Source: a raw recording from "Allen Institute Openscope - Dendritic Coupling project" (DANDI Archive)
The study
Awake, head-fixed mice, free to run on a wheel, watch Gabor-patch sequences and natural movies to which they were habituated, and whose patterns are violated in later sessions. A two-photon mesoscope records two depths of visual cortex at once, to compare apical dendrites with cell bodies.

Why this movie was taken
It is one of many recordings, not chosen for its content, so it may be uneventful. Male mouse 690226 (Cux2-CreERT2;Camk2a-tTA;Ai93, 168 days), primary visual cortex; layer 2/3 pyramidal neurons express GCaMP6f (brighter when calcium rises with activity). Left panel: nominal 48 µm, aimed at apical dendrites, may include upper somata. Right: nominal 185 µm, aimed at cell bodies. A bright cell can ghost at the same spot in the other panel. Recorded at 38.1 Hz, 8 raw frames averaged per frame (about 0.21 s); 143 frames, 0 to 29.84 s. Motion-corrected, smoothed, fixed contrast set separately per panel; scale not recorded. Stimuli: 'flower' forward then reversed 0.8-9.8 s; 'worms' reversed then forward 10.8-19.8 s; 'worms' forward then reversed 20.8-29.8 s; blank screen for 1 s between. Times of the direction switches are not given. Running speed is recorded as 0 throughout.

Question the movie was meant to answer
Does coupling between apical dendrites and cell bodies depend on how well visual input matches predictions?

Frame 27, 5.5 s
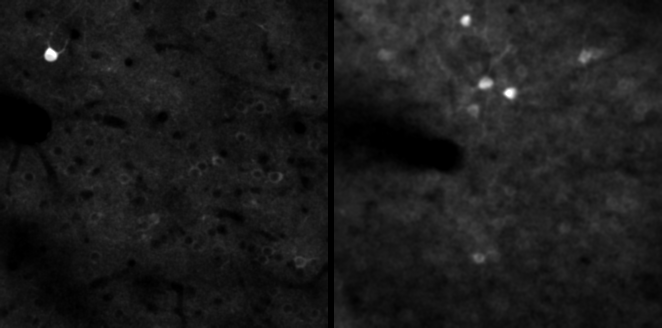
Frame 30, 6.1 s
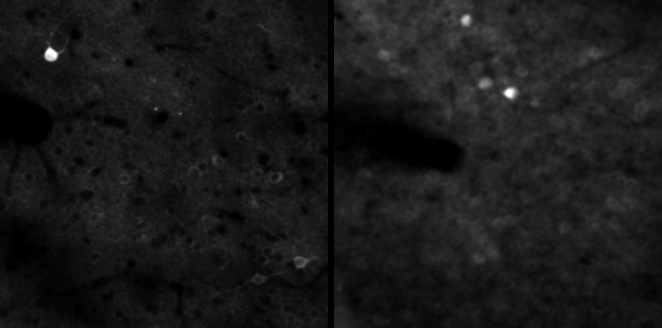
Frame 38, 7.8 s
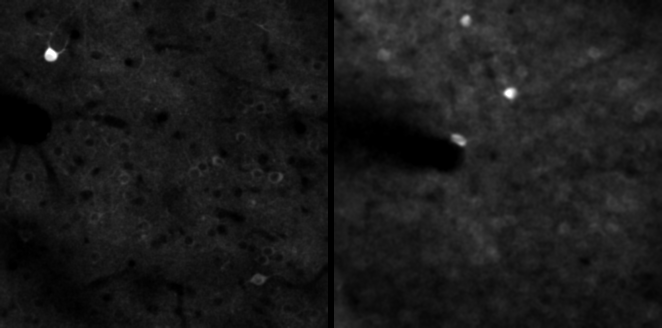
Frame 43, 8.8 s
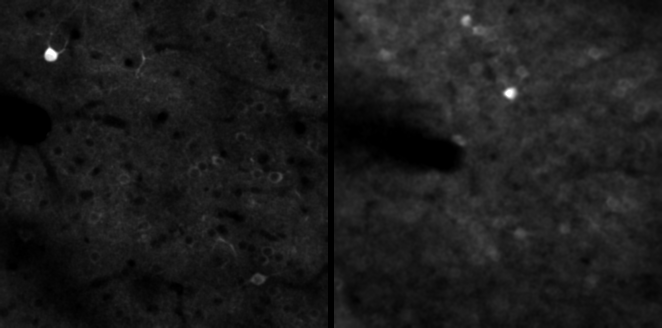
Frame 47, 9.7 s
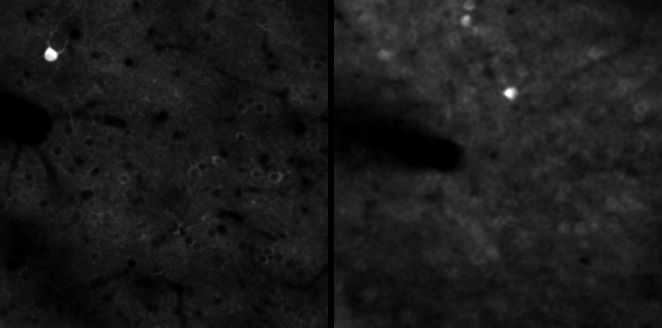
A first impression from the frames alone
A multi-cell activity series repeats in order at a 20 s lag in clips recorded as different movies. Seen: the deep pair is strong at 5.5 and 25.4 s. The two lower shallow somata follow at about 5.9 to 6.7 and 25.8 to 27.1 s. The vessel-side soma follows at 7.6 and 27.9 s, and the early cell's neighbour at 9.0 and 29.0 s, all at matching positions. The lag equals the spacing of the two forward-then-reversed clips (0.8 and 20.8 s). Known: sparse, precisely timed movie responses occur in mouse visual cortex, but they normally depend on the images shown. Inference: either the two clips were really the same movie, or these cells follow presentation order, shared low-level timing or a learned 20 s schedule. The last would be unexpected.

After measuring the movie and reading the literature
Brain cells replay one sequence 20 seconds later
In one mouse's visual cortex, 19 of 21 active spots lit up again at the same moments 20 seconds later in a clip labelled as a different film, but only from about 3.3 seconds into the clip; the same footage may have been shown twice, which could not be checked.

Two tests come first. The deciding one, the log of what was on screen, cannot be run here. A second, whether the middle clip opens with the same reversed footage as the last, came out against my reading (r 0.00).

What is seen is solid. In this one mouse and excerpt, 19 of 21 active sites picked from the first clip alone fired again 20 s later within 0.63 s; at control lags 0 or 1 did. Activity-map similarity peaks at 19.8-20.0 s in both planes, and among 28 sites firing twice the order correlation is 0.976. It is not repeated video, since the fine noise does not recur, and averaging 8 frames cannot copy events 20 s on.

The new detail is that only the later part repeats. In the first 3 s different cells fire (r -0.05); from about 3.3 s after onset the population becomes nearly the same (0.76-0.82 by thirds). That speaks against a sequence started at clip onset.

The cause is untested. In the same mouse six days earlier, 3 of 4 same-movie pairs share responses and 0 of 6 different-movie pairs do, although the strongest match is largely one bright branching cell. Lags of +3.6 and -3.9 s there suggest that direction switches 3.6-3.9 s into a clip and that the second part starts from its own beginning. Read this way, the main movie shows two different forward openings and one shared reversed part. I think the same footage was shown and the labels are wrong or incomplete, at about 65%.

Several results weaken this. The repeat starts 0.1-0.6 s before that switch estimate. Across all recordings same-label pairs match in 3 of 13 and different-label pairs in 5 of 30: labels predict little, but that may reflect unreliable responses as well as wrong labels, and in one mouse the cross-label matches are mostly early, few-cell responses that clip onset could cause. Placing the series on the same cells earlier favours reversed worms only weakly (p 0.023 uncorrected; another movie gives 0.04; worms forward-then-reversed 0.13).

A reversal-triggered, movie-independent sequence therefore remains possible, as does shared luminance or motion. One pair of clips cannot decide. Repeatable, sparse, precisely timed movie responses in mouse V1 layer 2/3 are known (PMC8397750); what is left is a repeat across labels that starts partway in. No paper on this dandiset was found. Stimulus identity should be checked before comparing violation responses here.

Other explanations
(a) A forward-to-reverse switch response independent of the movie: about 12%. For: starts near the estimated switch; the labels, taken as correct, require something like it. Against: it lasts over 5 s with cells at separate fixed times; one pair of clips only. The same mouse's worms-FR and Touch-of-Evil-RF share nothing (z -1.5), but switch in opposite directions, so this is no direct test.
(b) Similar low-level content (luminance, motion energy) in two different reversed movies: about 12%. For: would begin at the switch. Against: high similarity in most bins over 5 s; 0 of 6 different-movie pairs match in the same mouse. Image content not available to test.
(c) Same movie and labels wrong, with an unreliable forward part: about 7%. Against: different cells fire in the two forward parts. For: reliability is poor in many same-label pairs.
(d) Learned 20 s schedule or presentation order: about 3%. Against: nothing shared at 0-3 s; lag scatter 0.2 s. Clip onset and the 20 s clock cannot be separated, since gaps are fixed.
(e) Duplicate frames, motion, running, crosstalk: under 1%.

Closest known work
PMC8397750 (opened by term search), nearest: mouse V1 L2/3 calcium imaging, repeated identical movies evoke sparse, precisely timed episodes in each cell. Same: ordered episodes recurring at fixed movie times. Left as new: only that the repeat crosses movie labels and begins partway into the clip; if the footage was the same, nothing biological is new.
PMC10860604 (opened by term search): same group, pattern-violation responses in dendrites and somata; population averages, no ordered cell series in the passages read.
PMC10192216 (opened by term search): data paper for that earlier dataset.
PMC10849505 (abstract opening only): L2/3 V1 activity at expected but omitted stimuli; bears on the timing rival.
PMC7018721 (abstract opening only): sparse, reliable V1 populations for natural images.

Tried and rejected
Duplicated or spliced frames (rejected). ROI selection bias (effect survives picking from the first pass only, 19 of 21). Time-mirrored match between the two clips (1.04 against 4.04 direct). Whole-clip identity of responses (first 3 s differ). Series in the middle clip (only a faint deep echo). Gabor session as negative control (no match, all p>0.09). Cross-session series in the same cells: suggestive only. The common-shift null in a check restores self-overlap and was not used.

Processing: frames average 8 raw frames (0.21 s), smooth by 0.8-1.2 px, and are single planes, not projections. That blurs times below 0.2 s and may merge nearby structures, but cannot copy events 20 s on. The 30 s excerpt holds one pair of FR clips, so it cannot show how often the repeat occurs, and its second pass is cut at 29.84 s.

